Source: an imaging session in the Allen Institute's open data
# Rewarded without control: motor cortex when a brain-computer interface runs on noise

A mouse was meant to earn water by activating one neuron in its motor cortex. It collected 72 rewards in 74 trials, which looks like mastery. Yet the chosen neuron fired only three large bursts in the whole task. Random flicker in the optical signal moved the water port, and would have won about as many rewards with the neuron silent.

The session therefore shows something other than what it was built for: the upper layers of motor cortex in an animal, probably a novice, that only has to wait for water. The local cells were most active during the wait, from about a second after each trial began until just before the mouse licked. During the licking itself they went comparatively quiet. Over minutes, the set of cells doing the firing shifted while their total output stayed roughly level.

## The circuit and the experiment

Layer 2/3 of motor cortex combines input from sensory cortex, thalamus and frontal areas, and drives the deeper neurons that send commands to the brainstem and spinal cord. A brain-computer interface tests how flexible this layer is by making reward depend on one cell, the conditioned neuron. In the published version of this task, mice raised that cell's activity 2.2-fold within 40 trials while most of its neighbours changed little (Daie and colleagues, 2026, bioRxiv preprint).

Here, 180 neurons were imaged 150 µm deep in the primary motor cortex of a five-month-old female mouse, at 58 frames per second for 11.4 minutes of task. They carried a calcium indicator, apparently delivered by a virus, and their cell types are not recorded. Water restriction had begun only two days earlier, so training was presumably just starting. A short block of ten rewarded trials had been run a few minutes before.

Each trial opened with a tone and the withdrawal of the port. Fluorescence from the conditioned neuron above a threshold then stepped the port back towards the mouth. If it completed 13 steps within 10 seconds, the next lick released water.

A "burst" below means a clear, sudden rise in a cell's calcium signal. It probably reflects several spikes. Sparser firing goes unseen, and some of the smallest bursts may be noise. Bursts were rare, at 0.53 per cell per minute. The median cell produced three, 38 cells produced none, and the busiest tenth produced 43% of the total. All numbers come from this one session unless credited to other work.

## 1. Noise moved the port

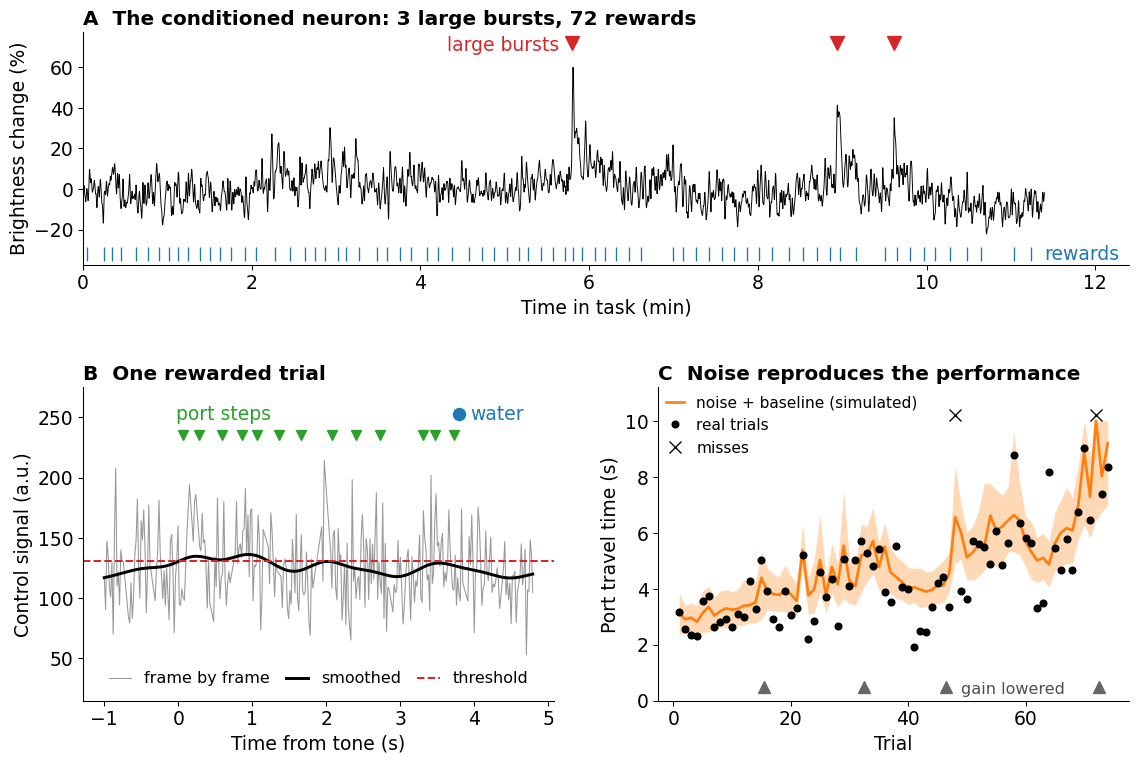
The conditioned neuron's resting brightness sat almost exactly at the threshold (panel B), which is also where the published protocol places it. Frame-to-frame flicker, most likely photon noise, made up 87% of the variance of its signal around that resting level. The signal was above threshold in 43% of frames. Upward flickers advanced the port and downward flickers cost nothing, so the mechanism worked as a ratchet.

A replica of the controller, fitted to this session and fed the real signal, predicted travel times on rewarded trials closely (correlation 0.93). Fed only random noise on top of the slowly changing resting brightness, it succeeded on 73 of 74 trials. Its median travel time was 4.6 seconds, against 4.2 in reality (panel C). Fed the real signal with the flicker smoothed away, it succeeded on just 6. The two real misses both coincided with faults in the real-time system.

Travel time lengthened from 2.7 seconds in the first ten trials to 6.4 in the last ten. This needs no explanation in terms of fatigue. The controller's gain was lowered four times, ending at 47% of its starting value, and the cell's resting signal faded by 17% as the whole field dimmed. With those changes included, noise reproduced the slowdown.

## 2. The conditioned neuron showed no convincing learning

The neuron could move the port when it fired. Its three bursts peaked 35 to 60% above its usual brightness (panel A above), and the first produced the fastest trial of the session: 1.9 seconds, where noise would have taken 4.1. The second saved about a second and a half and the third almost nothing. Large bursts never became a habit, however, and three is no more than the median cell produced.

Two observations point weakly the other way. The real signal delivered the port up to a quarter of a second sooner than the same signal shifted in time, so something in it was tied to the trial. But the whole field jumped 2% in brightness from tone to reward, probably an effect of the apparatus. The cell's own brightening during the approach was only 2 to 3%, and it did not grow with practice.

Also, over the first 40 trials the cell brightened by 9% against the surrounding tissue in the second before reward, a steeper rise than in 87% of cells. That resembles the published sign of learning. But it brightened just as much before the tone (11%), the raw signal that drove the port did not rise, and the trend disappeared over the full session. Smaller events may have become more frequent for a while without being aimed at the port.

The probable reason is that firing made too little difference. Reinforcement can single out a cell only if outcomes are better when that cell is active. Here silence paid almost every time, and a burst merely brought the water forward by a second or two. A short session and a rarely active cell would also have worked against learning.

## 3. The mouse timed its licks by the port

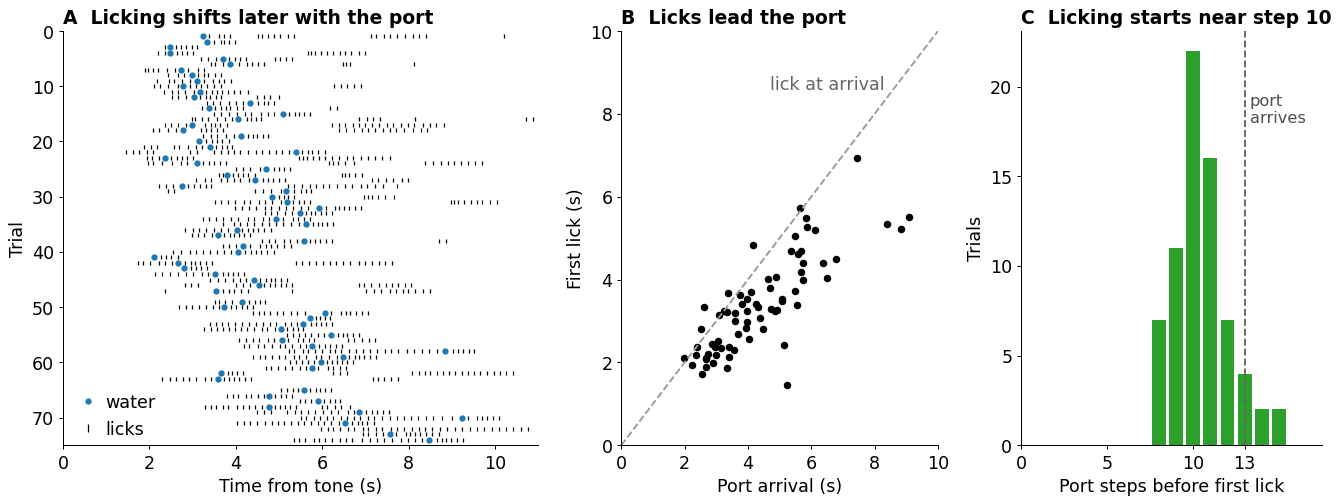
The mouse was nonetheless engaged. On 63 of 72 rewarded trials it began licking before the port arrived, typically 0.8 seconds ahead, at about 6.5 licks per second. As the port slowed, the first lick moved from 2.5 seconds after the tone in the first 15 trials to 4.4 seconds in the last 28. In terms of distance it barely moved, coming after a median of 11 steps early on and 10 later.

Because noise set the port's speed, chance supplied a test of whether the mouse followed a clock or the port. Leaving aside one long lapse, described below, the time of the eighth step predicted the first lick with a correlation of 0.87, and still 0.77 with the session-long trend removed.

Only licks that touched the port were recorded, and none did so before the eighth step, so a mouse licking the air all along would give the same result. But licking shook the brain slightly at its own rhythm, and that shaking stayed at its resting level until about the first contact, then more than doubled in power. The bouts seem really to have started then, although faint air licks cannot be excluded.

The mouse probably sensed the port with its whiskers, as the published apparatus is designed to allow, or heard the motor. No imaged cell responded detectably to individual steps. With steps only 0.3 seconds apart and a slow indicator, that is weak evidence of absence.

## 4. The layer fired before licking and quietened during it

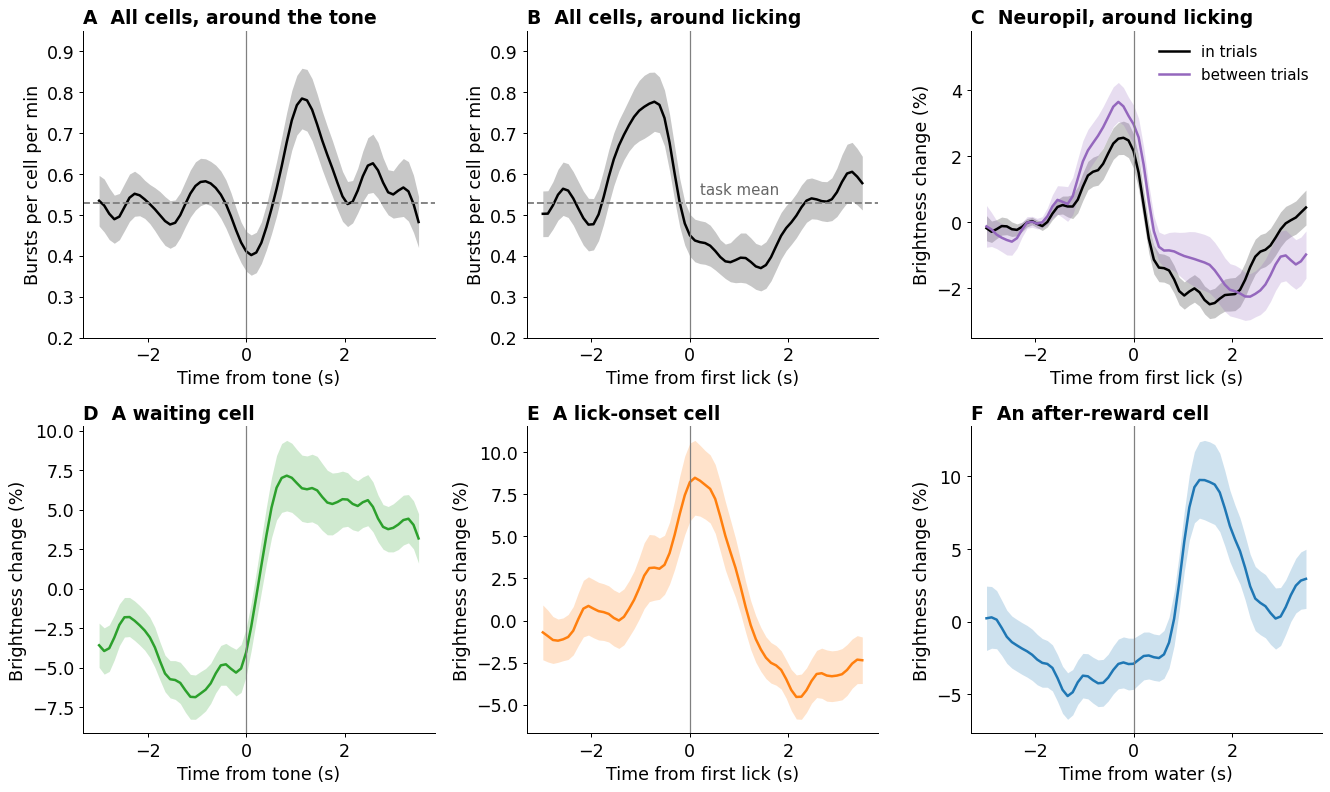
The population burst most while the mouse waited. Its rate ran about 40% above the task average around 1.1 seconds after the tone (panel A; shading shows standard errors). That is late for a simple response to sound. Timed from the first lick, it peaked 0.7 seconds beforehand (panel B). These may be two views of a single rise, since even on long waits the rate did not dip reliably between them. The rise was also modest. Over the whole wait, cells produced 0.62 bursts per minute, against 0.58 in lick-free moments between trials.

The clearer change came with licking, when the rate fell by nearly half. Across all 102 licking bouts, it dropped from 0.70 just before the bout to 0.38 during it, well below the task average. Randomly shifted timings never produced so large a difference (p < 0.001). Of the 69 cells with at least five bursts, 49 fired less during licking and 18 fired more.

Water was not the cause, because the rate was already down to 0.32 during the dry licks before reward. Nor were bursts simply harder to see while the mouse licked. The largest bursts halved as well, and artificial test bursts were about equally detectable in both periods.

The mouse also licked in 27 bouts between trials, with no tone and no approaching port. The neuropil, the mesh of axons and dendrites between cell bodies, behaved much the same in both settings (panel C). It brightened by 2.5% before licking in trials and by 3.5% before licking between trials, then dropped by about 4.5%. Part of that drop is probably tissue movement. Cell bursts in these few bouts showed no reliable fall.

This patch therefore seems more concerned with the run-up to licking than with driving the tongue. One possibility is preparatory activity that ends when the action starts, perhaps cut off by local inhibition. Another is that the cells drive forelimb, whisker or postural movements that the mouse makes while waiting and stops when it licks. In another licking task, widespread cortical activity during a delay largely tracked such anticipatory movements (Esmaeili and colleagues, 2021, Neuron). Body movement was not available here, so the two readings remain open.

## 5. A minority of cells clearly marked a phase of the trial

At face value, 133 of the 180 cells changed brightness with the phase of the trial, and 88 dimmed during licking. Those figures are misleading, because most patches of background tissue changed too. Licking is known to move the brain under the microscope (Ryan and colleagues, 2020, Journal of Physiology). Here, the way a cell flickered with each individual lick predicted its sustained brightening or dimming (correlation about 0.6), as expected if cells were sliding in and out of focus.

With the fluctuations shared by background tissue discounted, 34 cells (19%) remained tied to the trial, and so did about 7% of background patches. The count is rough. Gentler discounting left more than 100 cells and harsher discounting as few as five, since real shared activity is lost along with the movement.

Bursts, which movement imitates less easily, also point to a minority. About a fifth of the cells with at least five bursts concentrated them in one phase, where chance would give one in twenty. The wait, the licking and the moments after reward each had cells that favoured them.

Three of the clearest cells show the range (panels D to F above). One brightened at the start of the trial and stayed bright through the wait. One climbed to a peak at the first lick. Movement could still contribute to both. The third is the most convincing, firing 18 of its 33 bursts shortly after water, in a window covering only 23% of the time. Its timing was sharp, with the middle half of those bursts falling 1.0 to 1.2 seconds after delivery, yet it answered only a quarter of rewards. Licking typically stopped 0.7 seconds after water, so this cell might mark swallowing or the end of the bout.

## 6. Reading the trial's phase took tens of cells

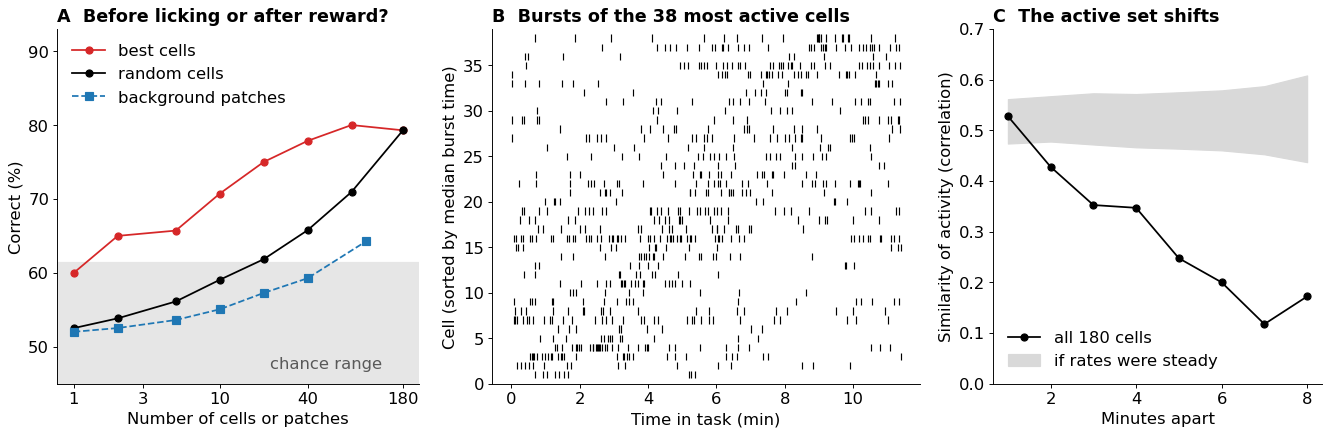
Single cells were unreliable witnesses. Asked to tell the second before licking from a second shortly after reward, on trials not used for training, a random cell was right 53% of the time and the conditioned neuron 56%. Chance could reach 61%. With background fluctuations discounted, forty random cells scored 66%, and all 180 scored 79% (panel A). The ten most informative cells reached 71%, so a small group held much of the usable signal.

Left uncorrected, the population scored 89%. But patches of background with little or no bursting scored 87%, so that higher figure need not reflect the cells' own firing. Even after correction, a hundred such patches scored 64%, and the cells' score ranged from 61 to 86% with the strength of the correction. Their bursts alone gave 69%.

One likely reason for the modest accuracy is sparseness. A cell may have a consistent preferred moment and still skip most trials, so a downstream neuron would have to pool many such inputs. Noisy imaging also contributes, and the spikes themselves may carry more.

## 7. The active cells changed over minutes

The population's output was roughly steady, at about 95 bursts a minute. The cells supplying those bursts changed (panels B and C). Across all 180 cells, the pattern of which were active correlated at 0.53 between neighbouring minutes and at 0.25 between minutes five apart. Cells with fixed rates would have given 0.52 at every separation.

Of the 38 busiest cells, 11 packed their bursts into one stretch of the session more tightly than chance allows. The readout of trial phase also aged, though changing movement artefacts could add to that. Trained on one half of the session, it scored 64% on the other half, against 79% when trained and tested on interleaved trials.

A drifting focal plane could imitate this, and one result supports that worry: cells that gained bursts also gained resting brightness (correlation 0.72). The order of events argues against it. In 37 episodes where a silent cell became active, it brightened by only about 3% beforehand. It then averaged 29% brighter over the ten seconds after its first burst. Brightness mostly followed firing, as lingering calcium would. The ranking of cells by their contrast against the background also held from start to finish (correlation 0.97).

Slow changes in each cell's excitability are a plausible but untested mechanism. Nothing need hold the total constant, since it varied as much as it would if the cells waxed and waned independently. Unseen changes in posture could also recruit different cells, and lingering calcium may make later bursts easier to see. If the turnover is real, it matters for a single-neuron interface, since a cell that is lively when chosen may be quiet five minutes later.

## 8. One lapse hints at arousal

Pupil size was not available, but one trial may offer a glimpse of brain state. On trial 64 the port arrived and the mouse left it untouched for 6.3 seconds. The neuropil sank 7% below its running level, then surged in the seconds before the mouse finally licked. No other dip stayed so low for several seconds, though briefer ones went deeper. During that approach the cells burst at about half their usual rate, but eight ordinary approaches were quieter still.

The tone and the moving port were thus not enough, on this occasion, to raise the layer's activity. A brief loss of arousal is a reasonable guess, but it rests on one trial.

## What the session shows

A near-perfect score concealed a task that the conditioned neuron hardly influenced. The mouse solved the problem it actually faced, which was to notice when the port was near and lick. Its motor cortex followed that problem, with sparse activity that was highest during the wait and fell during licking. The published study found learning-related changes in connectivity concentrated in cells active at a different moment, before the trial begins. Whether such cells could give this mouse control of the port would take a session in which the neuron's firing decides the reward.

